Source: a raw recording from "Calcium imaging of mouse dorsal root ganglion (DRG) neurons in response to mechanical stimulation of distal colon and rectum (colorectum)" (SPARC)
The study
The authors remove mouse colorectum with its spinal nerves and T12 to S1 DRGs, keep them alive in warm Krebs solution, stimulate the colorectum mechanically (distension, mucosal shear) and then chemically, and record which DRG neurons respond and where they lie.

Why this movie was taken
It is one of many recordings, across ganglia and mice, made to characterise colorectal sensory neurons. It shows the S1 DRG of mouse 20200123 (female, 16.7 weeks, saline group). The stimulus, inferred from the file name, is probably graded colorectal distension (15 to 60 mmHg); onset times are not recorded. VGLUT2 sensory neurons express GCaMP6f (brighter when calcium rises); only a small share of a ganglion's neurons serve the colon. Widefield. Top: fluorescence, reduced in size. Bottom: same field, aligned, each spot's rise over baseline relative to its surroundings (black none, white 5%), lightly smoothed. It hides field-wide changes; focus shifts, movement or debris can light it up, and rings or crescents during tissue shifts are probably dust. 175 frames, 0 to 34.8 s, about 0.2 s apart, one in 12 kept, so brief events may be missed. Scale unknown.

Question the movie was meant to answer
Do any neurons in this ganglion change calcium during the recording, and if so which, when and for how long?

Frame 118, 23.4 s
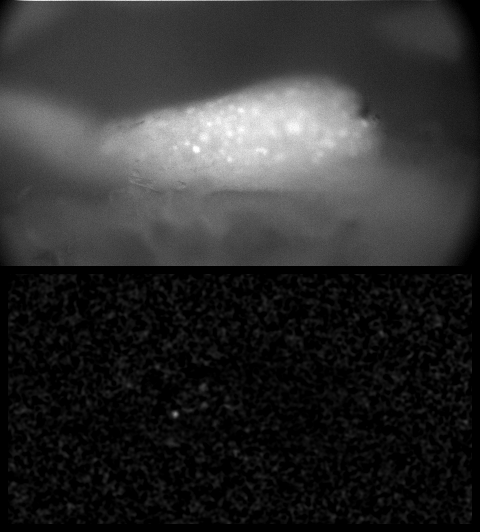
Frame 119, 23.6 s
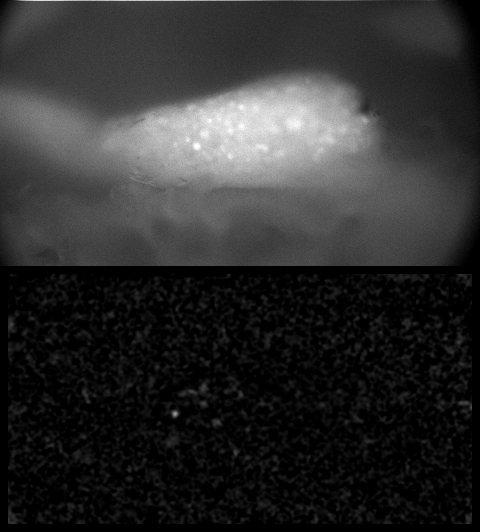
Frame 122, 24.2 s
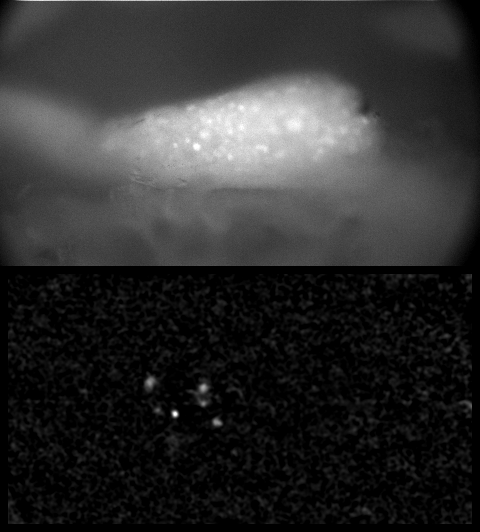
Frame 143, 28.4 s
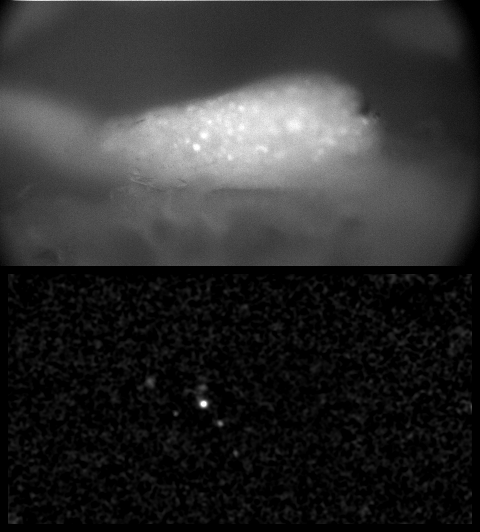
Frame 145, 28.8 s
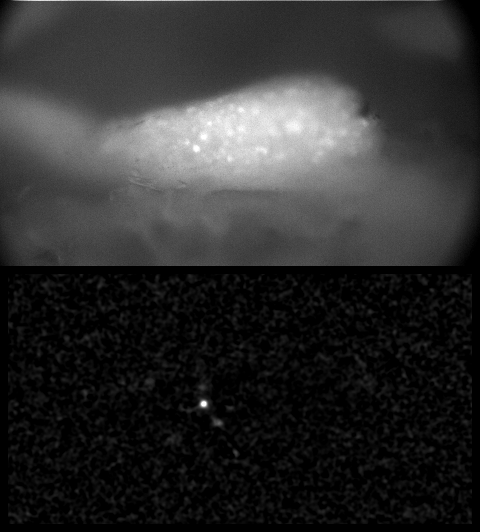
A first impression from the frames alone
A neuron ramps up during the fourth hold and stays high for at least 9 s, about 6 s beyond release. Seen: after at most faint earlier traces, this soma climbs over about 1.4 s (24.2 to 25.6 s), stays compact at the map's ceiling through the release and the final rest, and becomes visible in the raw fluorescence. Most other responders rise within 0.2 to 0.4 s and decay. Known: after a single spike, GCaMP6f in these somata decays within 1 to 2 s, so a passive tail is unlikely. Inference: this is either self-sustained afterdischarge, possibly in a high-threshold or newly sensitised afferent, or a spike-independent plateau such as store release, persistent depolarisation or failing calcium extrusion. The slow ramp leaves the plateau option open. Latched firing after a 5 s stretch would matter for visceral pain.

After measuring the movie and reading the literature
One gut-ganglion neuron switches on and fades slowly
During the last of four stretches of a mouse colon, one spot on one nerve cell brightened over about two seconds, did not fade for about five seconds after the stretch ended, and was still raised, though lower and slowly falling, throughout a second recording of the same focal plane that was very probably made afterwards.

What cannot be tested comes first: there is no nerve block, spike recording, viability marker or time stamp, so cause and mechanism are open. The evidence is one cell and one onset, in one of seven responding somata of this movie, and in none of the five other movies opened.

The brightening is real. Tissue displacement times four holds, the last at about 23.6 to 28.4 s, matching published 5-s pressure steps. The soma stood 27 grey levels above its surroundings early on, climbed mainly between 23.8 and 25.8 s, and ended at 42-43. A foot began near 20.6 s, before the fourth hold, which weakens the link to that hold. The core clips at the 8-bit limit. Pixels that never clip show the same step and no decay for about 5 s after release, then a small dip in the last 1.4 s (z 3.4). Four control somata did not rise and the spot stays fixed to the tissue as it slides back, so dust and focus are poor explanations. Alignment, smoothing and frame skipping could hide brief spikes but not create this step.

The new information is in lyr1_3, a shear recording of the same plane. The same spot is raised from start to end and is the clear outlier among 60 somata. Fine texture places lyr1_3 after this movie. My first comparison, on clipped pixels, gave 105% and 95% of the step; unclipped pixels give 70% falling to 58%, faster than reference somata fade. So the state is long but not permanent or perfectly steady. No spike-like steps were found; a 3.5% transient should have been seen, a 2% one perhaps not.

I favour a lasting calcium load that clears slowly (about 55%), which includes cell stress. Fast fused firing that slowly declines remains possible (about 25%), since spikes fuse above 4-8 Hz. The rise is narrower than the resting blob, so a compartment or a smaller overlapping neuron is possible; other responders show no consistent pattern. Thus the first reader was right that a quick passive tail fails, but afterdischarge is not shown and damage is not excluded.

The text read in PMC7991386 does not report it, and its animals apparently exclude this mouse. The nearest opened work, PMC11017743, shows spontaneously active sensory neurons above their true baseline. What is left as new is a single slow-fading step around a colon stretch. It merits a look in the full-rate, unclipped files, not a claim about pain.

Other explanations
1. Sustained fast firing that slowly declines, about 25%. For: spikes fuse above about 4-8 Hz, so a smooth trace can be firing; a slow fall in rate would look the same. Against: no steps, no visible shear response. Not excluded.
2. A second, smaller neuron overlapping the bright soma, about 15% (compatible with either mechanism). For: the rise is narrower than the resting blob (half-width 3.5 against 5.5 px bins), about 1 px off-centre. Against: inside the soma's outline. Other responders are mixed: rise wider than rest in D, equal in C, narrower in E and F, whose rest profiles are weak or blurred.
3. Permanent damage or bright debris, included above as stress; made less likely by the slow fall, but not excluded.
4. Movement, focus or dust, about 5%. Against: persists after displacement returns to zero, travels with tissue, control somata unchanged.
5. Quick passive decay of a train-evoked transient: contradicted by the plateau after release. A very slow decay is the leading account, not a rival.
6. lyr1_3 recorded first: disfavoured by the texture order.

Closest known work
Nearest: PMC11017743 (passages opened): spontaneously active DRG neurons in inflamed mice; lidocaine reveals their true lower calcium baseline. Same: calcium held above baseline. Differs: spike-driven, inflamed limb, GCaMP6s, in vivo. Left as new: 1 cell stepping up around a colon stretch and staying raised into a further recording.
PMC6513768 (opened in part): same type of preparation, optical plus intracellular recording; 8 Hz spikes fuse. Differs: no lasting elevation in passages read.
PMC7991386 (opened in part): single-spike transients last about 1.31 s; baseline rises above 0.5 Hz stimulation. Differs: no latch in passages read.
PMC5117853 (passages): inflammatory mediators change mechanical sensitivity; spikes unresolved above 10 Hz. No such latch in passages read.
PMC3791392 (passages): ongoing transients in colonic afferent endings during maintained stretch; endings, not somata.
PMC13441080, PMC6992651 (abstracts only): plateau potentials and afterdischarge in spinal neurons.

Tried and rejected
Display-ceiling artefact: the map clips, but raw and never-clipped pixels show the step. Clipping did, however, produce a false impression of constancy in my first comparison with lyr1_3, now corrected. Aligning, smoothing, and keeping one frame in 12 cannot make a lasting step in the raw panel; they can hide brief spikes. Focus or motion: see controls. Dating recovery from lyr0 and lyr2: blur-matched fractions about 0.45 and about 0, but planes differ and the method is not validated across planes. The lyr2 value would fit a return to baseline, the lyr0 value would not fit a low start; neither was used. Other latched cells: late differences at 175,148 and 215,156 belong to repeatedly fluctuating cells. Ten literature searches of open titles and abstracts found no lasting post-distension elevation in DRG somata.

